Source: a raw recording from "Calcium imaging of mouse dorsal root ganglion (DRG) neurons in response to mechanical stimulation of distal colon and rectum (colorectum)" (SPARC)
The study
The authors keep mouse DRGs alive ex vivo, still connected to the colorectum, and record which sensory neurons respond to mechanical and chemical stimulation of the gut, and in which ganglia.

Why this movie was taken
It is one of many recordings collected ganglion by ganglion to survey colorectal sensory neurons; nobody chose it for what it shows. It is the S1 DRG of a male mouse, 18.1 weeks, zymosan group. VGLUT2 neurons express the calcium sensor GCaMP6f (brighter when calcium rises). Widefield; 175 frames, one in 12 of 2100 kept, over about 35 s (timed from this mouse's other recordings), so brief events can be missed. The stimulus, read from the file name, is probably graded distension (15 to 60 mmHg); onset times and scale are not recorded. Top: fluorescence as deposited, reduced in size. Bottom: the same field, aligned, showing each spot's rise over baseline relative to its surroundings (white 11%), lightly smoothed. It hides field-wide changes; movement, focus shifts or debris can light it up, and rings or crescents are probably dust. Only a small share of a ganglion's neurons serve the colon.

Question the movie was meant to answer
Do any neurons in this ganglion change their calcium signal during the recording, and if so which and when?

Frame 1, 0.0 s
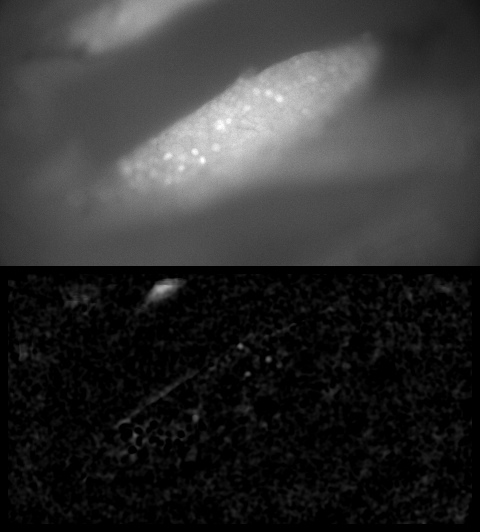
This S1 dorsal root ganglion is a capsule packed with sensory neuron somata, each sending one branch to the periphery and another to the spinal cord. From other work, colorectal afferents in sacral ganglia travel largely in the pelvic nerve. Stretch of the gut wall opens mechanosensitive channels in their endings, and the resulting spikes invade the soma, where voltage-gated calcium channels admit calcium that GCaMP6f reports. Probable graded distension tests which somata are recruited; zymosan treatment is commonly used to sensitize these afferents.

Most neurons appear to be at rest: somata form a dim mosaic, with about a dozen standing out. Steady brightness alone cannot show firing, since it may reflect more sensor, higher resting calcium or a shallower position. Three or four soma-sized spots in the middle of the ganglion sit slightly above baseline, perhaps from earlier or spontaneous activity, but one frame cannot establish a transient. At one end, a cluster of somata reads below its surroundings; these cells may have lower calcium now than later, or the tissue may lie at a slightly different focus. The faint line along the capsule edge favours some displacement, which could also explain the glow in the neighbouring tissue.

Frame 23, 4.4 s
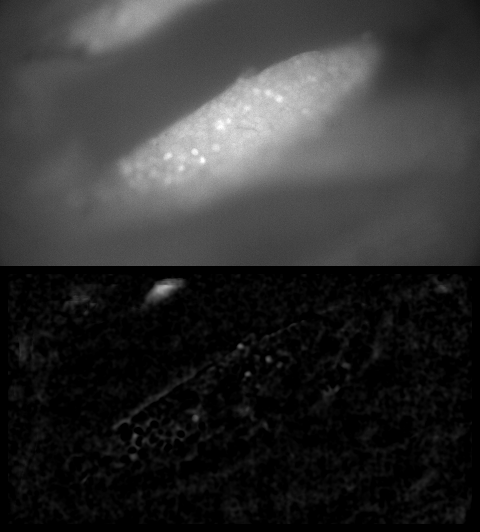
No neuron visibly begins a calcium response in these 4.4 s, so colorectal afferents in this ganglion are probably either not yet stimulated or below threshold. Without a recorded onset, the frames cannot say which.

The three or four mid-ganglion somata that began slightly above baseline hold almost the same level throughout. In a published preparation of this kind, somatic GCaMP6f separated single spikes at up to 4 per second [PMC6513768], so the signal starts to clear within a fraction of a second once firing stops. A level this flat therefore weakens my suggestion of a fading earlier response. Steady firing could sustain it, but a slow drift, such as bleaching or focus, is as likely.

The end cluster also stays below its surroundings, with lit gaps between the cells. Because these neighbouring somata share the offset and the capsule edge remains outlined, a fixed difference in tissue position or focus is likelier than many neurons holding calcium low together.

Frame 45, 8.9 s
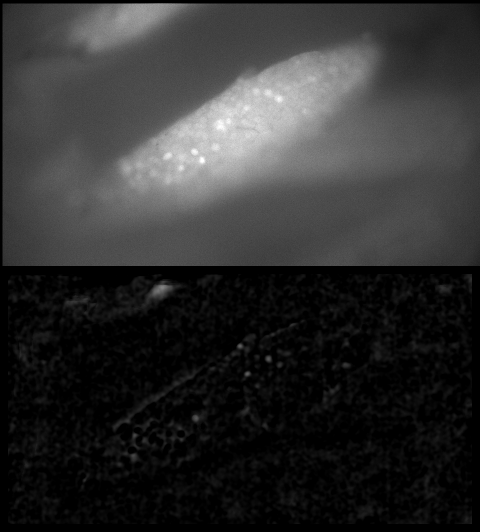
Still no sensory neuron starts a calcium transient, so up to 8.9 s the sampled frames give no sign that colorectal afferents have been recruited. The mid-ganglion somata that sat slightly above baseline stay close to that level, and the end cluster stays below its surroundings. A slow offset from focus or bleaching looks likelier for both groups than changing activity, although steady low-rate firing is not excluded for the brighter cells.

What does change is mechanical. After more than six still seconds the ganglion starts to shift at about 6.4 s, by roughly half a soma diameter at 8.9 s, and the glow in the neighbouring tissue weakens with it. In earlier work with this kind of preparation the colorectum was filled in 5 s steps of 15, 30, 45 and 60 mmHg, with nifedipine in the bath to quieten gut muscle [PMC6513768]. A first, gentle step pulling on the attached nerve is therefore a reasonable guess, but stage or bath drift would look the same, and one small shift cannot establish stimulus onset. A soma would need to brighten independently of its neighbours to count as responding.

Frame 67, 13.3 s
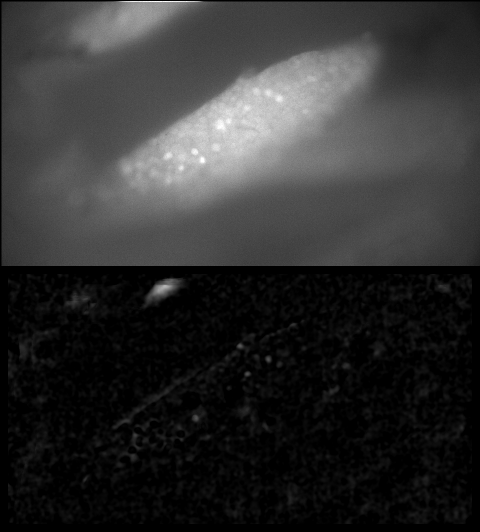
No sensory neuron begins a distinct calcium transient between 8.9 and 13.3 s, so the sampled frames still give no sign of colorectal afferents being recruited. The mid-ganglion somata keep their small, steady elevation. That flatness again fits a slow offset better than a burst of spikes, though sustained low-rate firing remains possible.

The ganglion completes a small excursion. Its displacement peaks at about 9.3 s, at less than one soma diameter, and falls back mainly between 10.3 and 10.9 s, while the glow in the neighbouring tissue returns in step. From about 12.5 s the tissue begins to creep the same way again. The excursion lasted about 4.5 s, close to the 5 s pressure steps used in earlier work of this kind [PMC6513768], so a mild filling of the colorectum may have tugged on the ganglion; drift is not excluded. The end-cluster somata also lie slightly less far below their surroundings. Because they ease together, a small change in position or focus is likelier than a shared calcium rise.

The ganglion moves little here and stays in focus, so the absence of a response is fairly trustworthy for all but weak changes.

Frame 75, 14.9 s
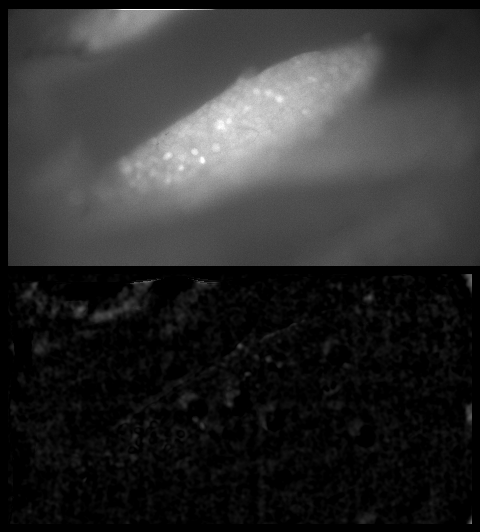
The ganglion is displaced again in the same direction, and faster, but no sensory neuron begins a separable calcium rise. The creep that began at about 12.5 s quickens from 13.7 s, and by 14.9 s the tissue has moved about one and a half soma diameters, already more than twice the earlier excursion. The adjoining tissue's glow gives way to a band along its edge facing the ganglion, which fits displacement rather than activity there.

The slide also tests the earlier offsets. The mid-ganglion somata lose part of their small elevation, the end cluster loses most of its deficit, and the brightest soma gains slightly, all as the tissue moves. Opposite changes tied to one movement favour position or focus, and further weaken steady firing in the brighter cells. New patches among the mid-ganglion somata are broad and paired with dark areas, as expected when tissue slides past fixed dust. A small protrusion at the ganglion's far tip also begins to glow.

A second, larger displacement is what a higher pressure step in the colorectum would produce, though stage or bath drift remains possible. If it is distension, no afferent soma has visibly responded yet.

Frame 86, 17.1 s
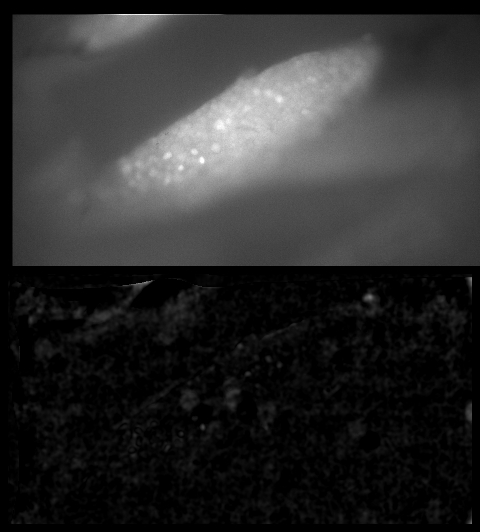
The ganglion finishes its second slide about two and a half soma diameters from rest, still without a soma showing a calcium rise separable from the movement. The displacement slows after about 16.1 s and then nearly stops, as soft tissue would when a steady pull is held. A sustained pull from a distending colorectum would do this, but so would a stage or bath step.

The clearest brightening is at the far tip, where the protrusion already glowing at 14.9 s strengthens beside a small dark core and stays lit. A single responding neuron there cannot be ruled out. Yet its rise coincides with the slide, it sits on an exposed edge, and a bright and dark pair is what displacement produces, so a change in position or focus is likelier. The broad mid-ganglion patches strengthen beside their dark partners as the tissue shifts, then weaken slightly, as fixed dust would predict.

The brightest soma holds roughly the small gain it made as the tissue slid, and a few mid-ganglion somata keep only faint elevations. Any distension under way has therefore not visibly recruited them.

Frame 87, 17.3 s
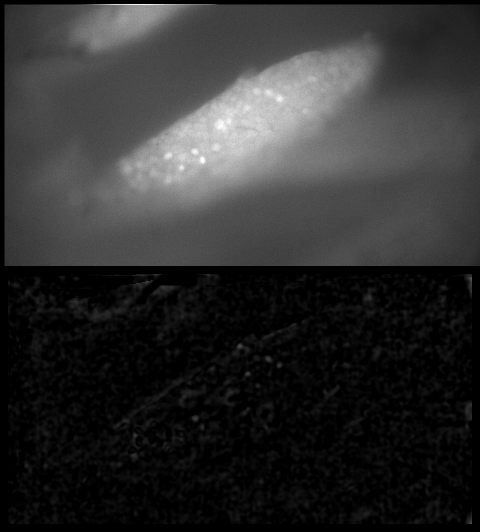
The ganglion recoils most of the way toward its earlier position within about 0.2 s, far faster than it slid out, and no sensory neuron starts a clear calcium transient. The pull had lasted about four to five seconds, from the first creep at about 12.5 s, and it ends about 6.5 s after the first, smaller excursion fell back. Two releases do not make a rhythm, but a pull that lets go this abruptly suits a pressure being switched off. A nerve slipping free, or a bath or stage jolt, could also do this.

The recoil also tests the far-tip protrusion. Its signal more than halves in the same step and the broad mid-ganglion patches nearly disappear, which strengthens the case for position or focus over a responding neuron. A few mid-ganglion somata regain a faint elevation while the brightest soma loses some of its own. Since these small changes coincide with the jump and the capsule edge sharpens along with them, they are probably residual displacement rather than afferent recruitment.

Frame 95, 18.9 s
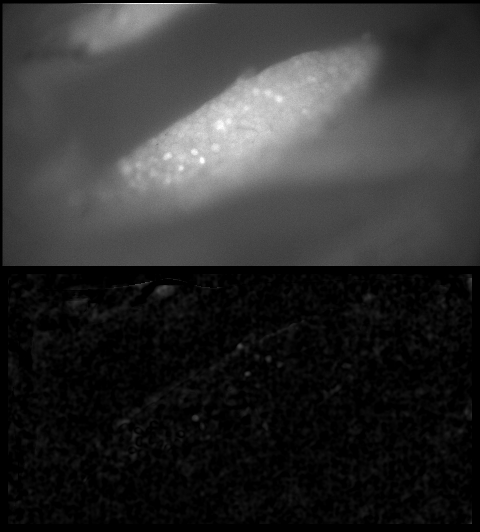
The ganglion finishes its recoil by about 17.5 s and then rests for a little over a second, with no sensory neuron starting a calcium transient. As it returns, the earlier pattern comes back: the neighbouring tissue glows again, the end-cluster somata read below their surroundings with lit gaps between them, and a few mid-ganglion somata keep their small elevation. A pattern restored together with position strengthens the case for displacement or focus over changing calcium.

One soma beside the end cluster stays slightly raised, as it was from the start of the recording. It dipped while the ganglion was pulled and recovered on the return, just as the mid-ganglion somata did, so its level also follows position rather than a burst.

Between 18.7 and 18.9 s the neighbouring glow drops sharply and the capsule edge and end-cluster outlines soften together, so the tissue has probably begun moving again. That puts the starts of the three movements at about 6.4, 12.5 and 18.9 s. Spacing this even suggests a timed stimulus such as stepped gut filling more than haphazard drift. If the gut is being stretched, the sampled frames still show no afferent soma recruited.

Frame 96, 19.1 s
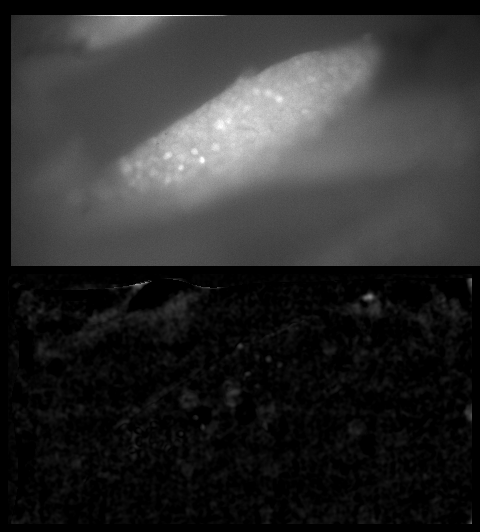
The ganglion is pulled out of place a third time, and no sensory neuron shows a calcium rise separable from that movement. It moves in the same direction as in the earlier excursions, but most of this displacement takes only about 0.2 s, where the previous slide built up over more than two seconds. A stronger, faster filling of the colorectum would do this.

The same pattern returns with the position: the far-tip protrusion brightens again, broad mid-ganglion patches reappear beside dark partners, and the neighbouring tissue shows its edge band. A stretch-sensitive neuron at the tip could fire with each pull, and GCaMP6f can rise and fall quickly enough to separate single spikes [PMC6513768], so speed alone does not exclude it. What counts against it is that the signal comes with a dark partner and appears together with many signs of movement.

The soma beside the end cluster loses about half of its remaining elevation in this step, as it did during the previous slide, which weakens slow tonic firing there. Pressure steps would explain repeated pulls in one direction better than gut contraction, if the bath contains nifedipine as in earlier work of this kind [PMC6513768]. Stage or bath movement remains possible.

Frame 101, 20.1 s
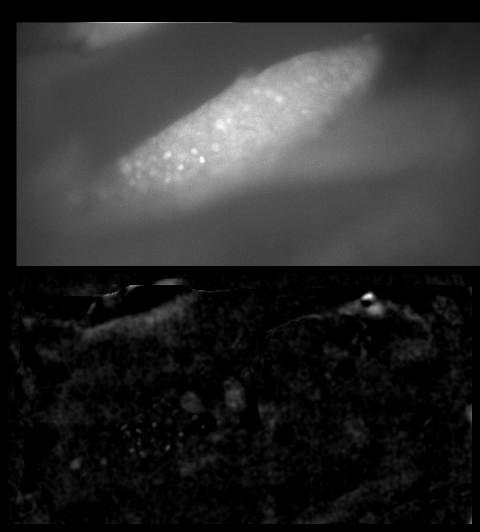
The pull on the ganglion continues, now slowly, and carries it further than the previous slide, still without a calcium rise I can separate from movement. The displacement keeps growing in the same direction, to more than three soma diameters by 20.1 s, so the 0.2 s jump was only its start.

The ganglion is probably tilting or changing depth as well. From about 19.5 s the end-cluster somata, which earlier read below their surroundings, turn into a group of small bright points and look crisper in the raw fluorescence. Meanwhile the mid-ganglion row softens and loses most of its faint elevation. Many neighbours sharpening together fits focus better than shared firing, although one responding cell could be hidden among them.

Two faint soma-sized spots just beyond that end, perhaps outlying neurons, brighten gradually over the same second. The brighter one had also risen slightly during the previous pull and vanished after its release, so it too seems to follow position. The far-tip protrusion strengthens beside its dark core and a second bright patch, a pairing that favours displacement over a responding soma. Gut filling remains the best guess for what is pulling, without proof.

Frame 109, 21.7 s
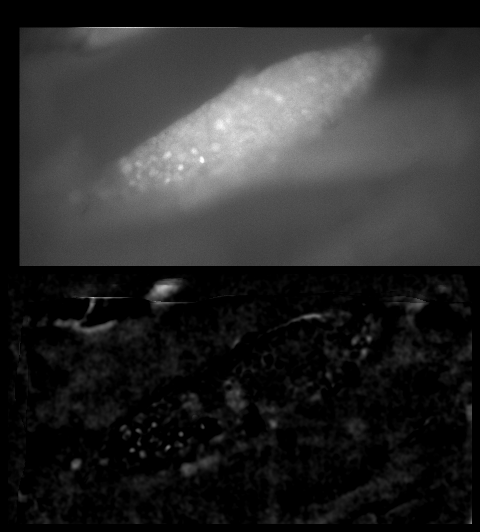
The ganglion slips back briefly and is then drawn steadily further, with no neuron's calcium rise clearly separable from the movement. Its displacement grows until 20.5 s, drops by about half a soma diameter at 20.7 s, as if something caught and released, and then increases smoothly to a new maximum at 21.7 s.

The far-tip protrusion loses its signal between 21.1 and 21.5 s. By then the pull has carried that edge to the border of the imaged field, so its loss says nothing about calcium.

The end-cluster somata stand out more strongly against darker surroundings, somata near the tip have been brightening from about 20.9 s, and mid-ganglion somata become dark with lit rims as the capsule edge sharpens. Both ends of the ganglion come into focus while its middle blurs, as expected if a domed ganglion is lifted or tilted through the plane of focus. Shared firing would not blur the middle, though one responder could be masked. The brighter outlying spot keeps rising with the end cluster and the displacement, so focus remains the likelier cause.

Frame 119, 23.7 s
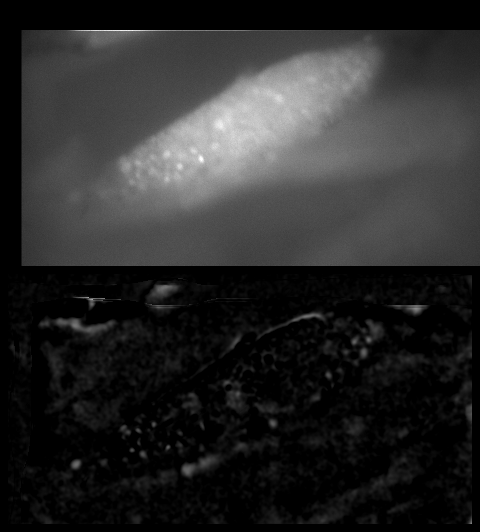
The pull on the ganglion creeps to its furthest extent at about 23.5 s, some five soma diameters from rest, and begins to ease by 23.7 s, with no neuron showing a calcium rise clearly separable from the movement. It has now been displaced for almost five seconds, again close to the 5 s pressure steps of earlier work [PMC6513768].

Somata near the far tip brighten as a group until about 22.7 s, then nearly level off. So many neighbours rising together as the tissue creeps fits tilt or focus better than colorectal afferents, which should be scattered and few. At 23.7 s the end-cluster somata dim and partly turn into crescents, while the neighbouring tissue's band fades. That shared change suggests renewed displacement rather than calcium clearing from many cells.

The brighter outlying spot rises, holds level and then dims at 23.7 s, together with the end cluster and the lower-margin spots. Its course follows the displacement of the ganglion so closely that focus explains it better than a neuron encoding stretch, although a neuron driven in proportion to the pull would look similar.

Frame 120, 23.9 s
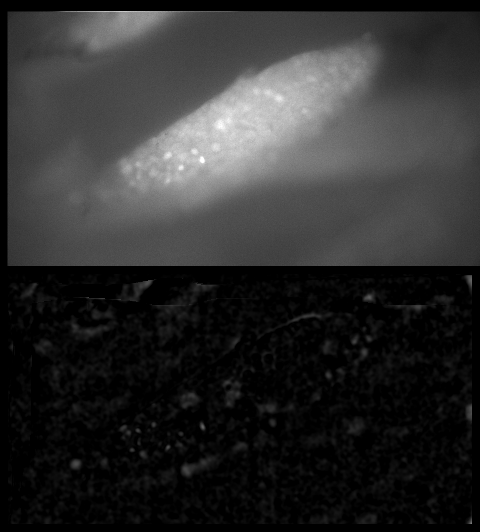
The ganglion recoils most of the way toward its earlier position within about 0.2 s, and no sensory neuron starts a new calcium rise. This third, longer pull ends as suddenly as the second, about 6.5 s after it, so the releases at about 10.8, 17.2 and 23.8 s are evenly spaced. A timed pressure being switched off would do this; a slipping stage would be unlikely to keep such time.

The position-linked signals fade in the same step. Somata near the far tip dim together, the mid-ganglion cells largely lose their dark centres and lit rims, and one spot along the ganglion's lower margin loses half its remaining signal. Changes this widely shared come from displacement or focus.

The brighter outlying spot dims too, by more than a quarter in this step, a little less than the tip cells. What remains could be calcium still clearing, but parts of the end cluster also stay lit and the ganglion has not fully returned, so a lingering tilt or depth change accounts for it.

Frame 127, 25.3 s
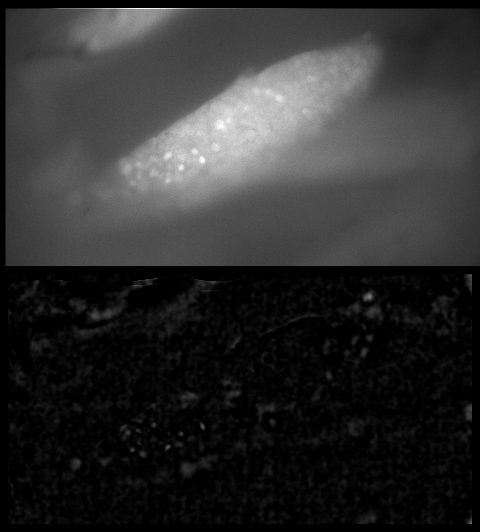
The ganglion completes its recoil by about 24.1 s, rests for roughly a second, and is probably being displaced again by 25.3 s, with no sensory neuron starting a calcium rise separable from movement. It comes to rest more than one soma diameter from where it began, further off than after the previous release, and the neighbouring tissue's original glow does not come back; only a changed edge band does. Soft tissue stretched by a strong pull would recover incompletely like this. At 25.3 s the capsule edge re-emerges and the far-tip protrusion brightens.

The outlying spot, my most separate candidate, dims after 23.9 s, stays faint through the rest, and recovers slightly as the tissue starts to shift. Decay over a fraction of a second could be calcium clearing from a neuron, but a partial recovery alongside renewed movement fits focus or tilt better.

The end-cluster somata remain small lit points and crescents rather than returning to their earlier deficit. Their shared, nearly steady pattern suggests that the ganglion came back at a slightly different depth or tilt, although sustained calcium in one of them could be hidden there.

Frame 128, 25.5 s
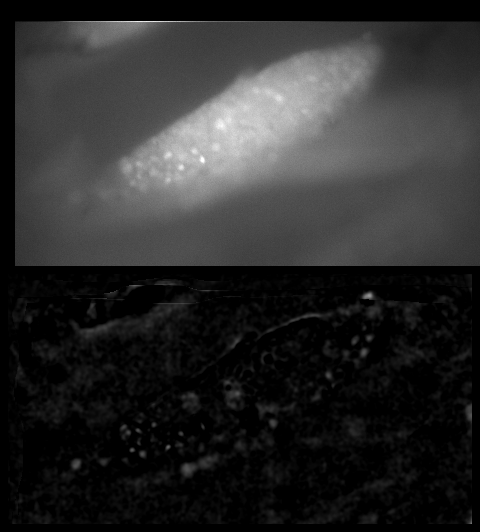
The ganglion is pulled out of place a fourth time, in about 0.2 s, and no sensory neuron starts a calcium rise separable from that movement. It moves abruptly in the same direction as before, confirming the renewed displacement suspected at 25.3 s.

Mid-ganglion cells again show dark centres with lit rims, the capsule edge sharpens, and the neighbouring tissue's edge band returns. That these signs recur with each strong pull further favours position or tilt over recruited afferents. The spot along the lower margin and the outlying spot brighten by about half within the step, as do somata near the far tip, so they behave alike and follow the movement. The end cluster keeps its scattered pattern of points.

The four displacements began at about 6.4, 12.5, 18.9 and 25.4 s, just over six seconds apart, all in one direction, and the first three grew successively larger. In earlier work with this kind of preparation the gut was filled in four 5 s steps, at 15, 30, 45 and 60 mmHg, with nifedipine present to quieten its muscle [PMC6513768]. Pressure steps transmitted along the nerve are therefore the likeliest cause, and rhythmic gut contraction or accidental stage movement less likely.

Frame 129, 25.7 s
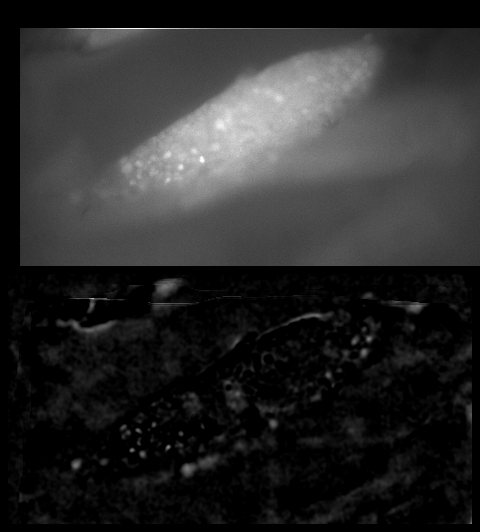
The fourth pull carries the ganglion further, so the jump at 25.5 s was only its first part, and still no sensory neuron shows a calcium rise separable from movement. The displacement grows by another third, and the neighbouring tissue's edge band becomes narrower and sharper.

The end-cluster somata regain crisp outlines within 0.2 s, so their softness during the jump was probably motion blur or brief defocus. They gain modestly as a group, which fits refocusing better than a burst of spikes in any one of them.

The far-tip protrusion fades as the pull carries that edge toward the border of the imaged field, so its loss carries no information about calcium. Somata just inside the tip, the outlying spot and the lower-margin spots all brighten by about a third or more as the tissue moves. Cells and spots at opposite ends of the ganglion rising in proportion to the same displacement point to depth or tilt. A stretch-encoding afferent could follow the pull in the same way, but nothing here sets one apart.

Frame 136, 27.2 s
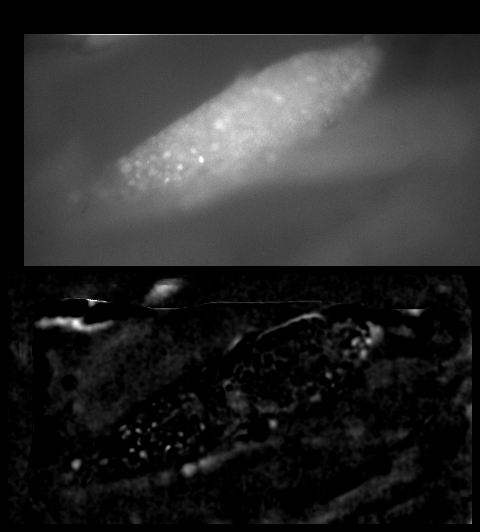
The fourth pull changes from a jump into a slow creep, and no sensory neuron shows a calcium rise separable from it. The ganglion is displaced gradually further through 27.2 s, and the neighbouring tissue's edge band lengthens and brightens with it. The third pull also began with a jump and then crept. A constant load on a viscoelastic nerve and gut would do this: fast elastic give followed by slow stretch, as when the colorectum is held at a fixed pressure.

Somata near the far tip brighten as a group, as they did during the third pull's creep. Afferents firing to each stretch could repeat like this, but the brightening includes a diffuse glow along the exposed tip and involves many neighbours, which fits position or tilt better. The outlying and lower-margin spots rise by about a sixth as the pull deepens, and the end-cluster somata gain little. Because the rises scale with displacement in many places at once, none can be taken as a neuron encoding increasing stretch.

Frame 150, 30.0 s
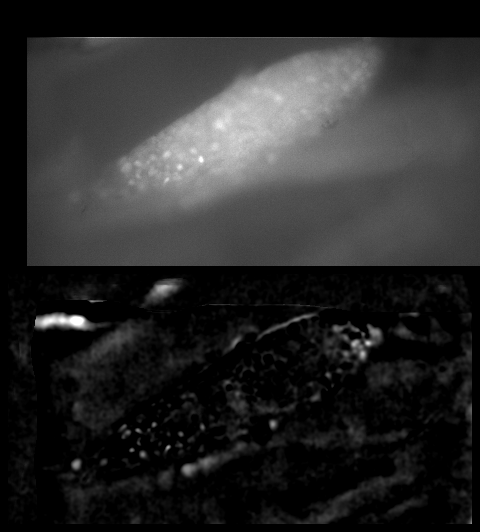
The ganglion creeps to the end of its fourth pull, the largest, about six soma diameters from rest, and is then held there, with no sensory neuron showing a calcium rise separable from the movement. The displacement grows until about 28.4 s and then barely changes. The neighbouring tissue's edge band brightens over the same period and levels off, so its signal again follows position. A colorectum held at its highest pressure would hold the ganglion like this.

The far-tip group strengthens, mostly early, and now forms a lit mesh around dark, cell-sized gaps. GCaMP6f fills the cytoplasm, so firing should brighten whole somata; the mesh fits shifted or refocused cells better, although one responder could be hidden there.

The outlying spot, the lower-margin spots and the end-cluster somata gain about a tenth during the creep and stay level during the hold. Slowly adapting afferents could fire steadily during held stretch, but without a distinct onset or decay these plateaus do not show it. If this is the noxious end of the pressure range, any high-threshold afferents in view give no response that stands clear of the movement.

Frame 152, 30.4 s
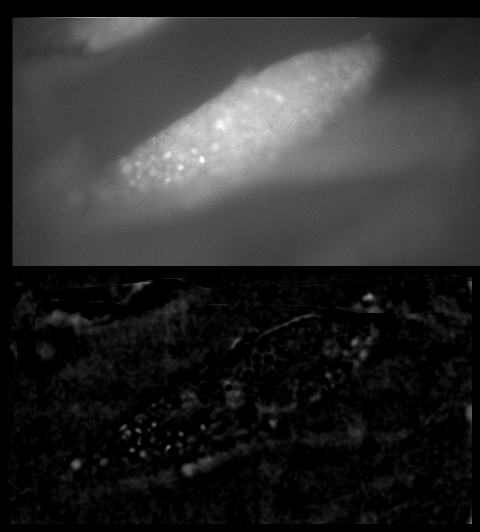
The ganglion recoils abruptly between 30.2 and 30.4 s, ending the fourth pull after about five seconds, and no sensory neuron starts a separable calcium rise. It comes back by roughly half, so the return is still incomplete. This release follows the previous one by 6.5 s, the same spacing as between the earlier releases, which again suits pressure steps switched off on a timer.

The far-tip group loses between a quarter and two thirds of its signal, cell by cell, in or around this step. The two lower-margin spots fall by about a third, and the outlying spot and the end-cluster somata by about a fifth to a quarter. Single-spike signals can fade quickly in these neurons, so speed alone does not rule out calcium, but a loss shared across the whole ganglion with the recoil does not look like a few afferents falling silent.

The far-tip protrusion comes back into the imaged field and glows again at this intermediate position. The outlying spot stays partly lit, as it did just after the third recoil, when the ganglion was also short of its resting place, so lingering tilt is the simpler explanation.

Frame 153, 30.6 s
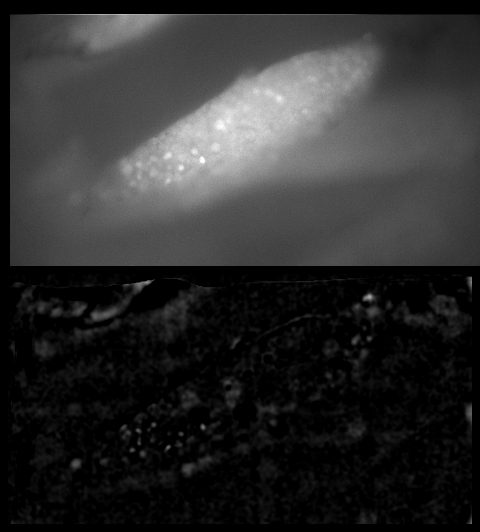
The ganglion keeps returning after its abrupt release, but more slowly, and no sensory neuron starts a calcium rise separable from that movement. Its displacement falls only a little more, so most of the recoil was over by 30.4 s. Viscoelastic tissue settling after a pull would slow like this, as would a gut still emptying.

Signals tied to position follow the return: the capsule edge and the rims of mid-ganglion cells fade, and the neighbouring tissue's edge band changes shape. Both lower-margin spots dim again and so does the outlying spot. Calcium clearance could produce such declines, but they follow the continuing shift.

The end-cluster somata keep the same pattern of points, slightly dimmer. The brightest soma, beside that cluster, gains slightly. It gained in the same way after the third recoil, at a similar position, so its level seems to depend on where the ganglion lies rather than on a response. If the gut was stretched, its release evokes no clear off-response here.

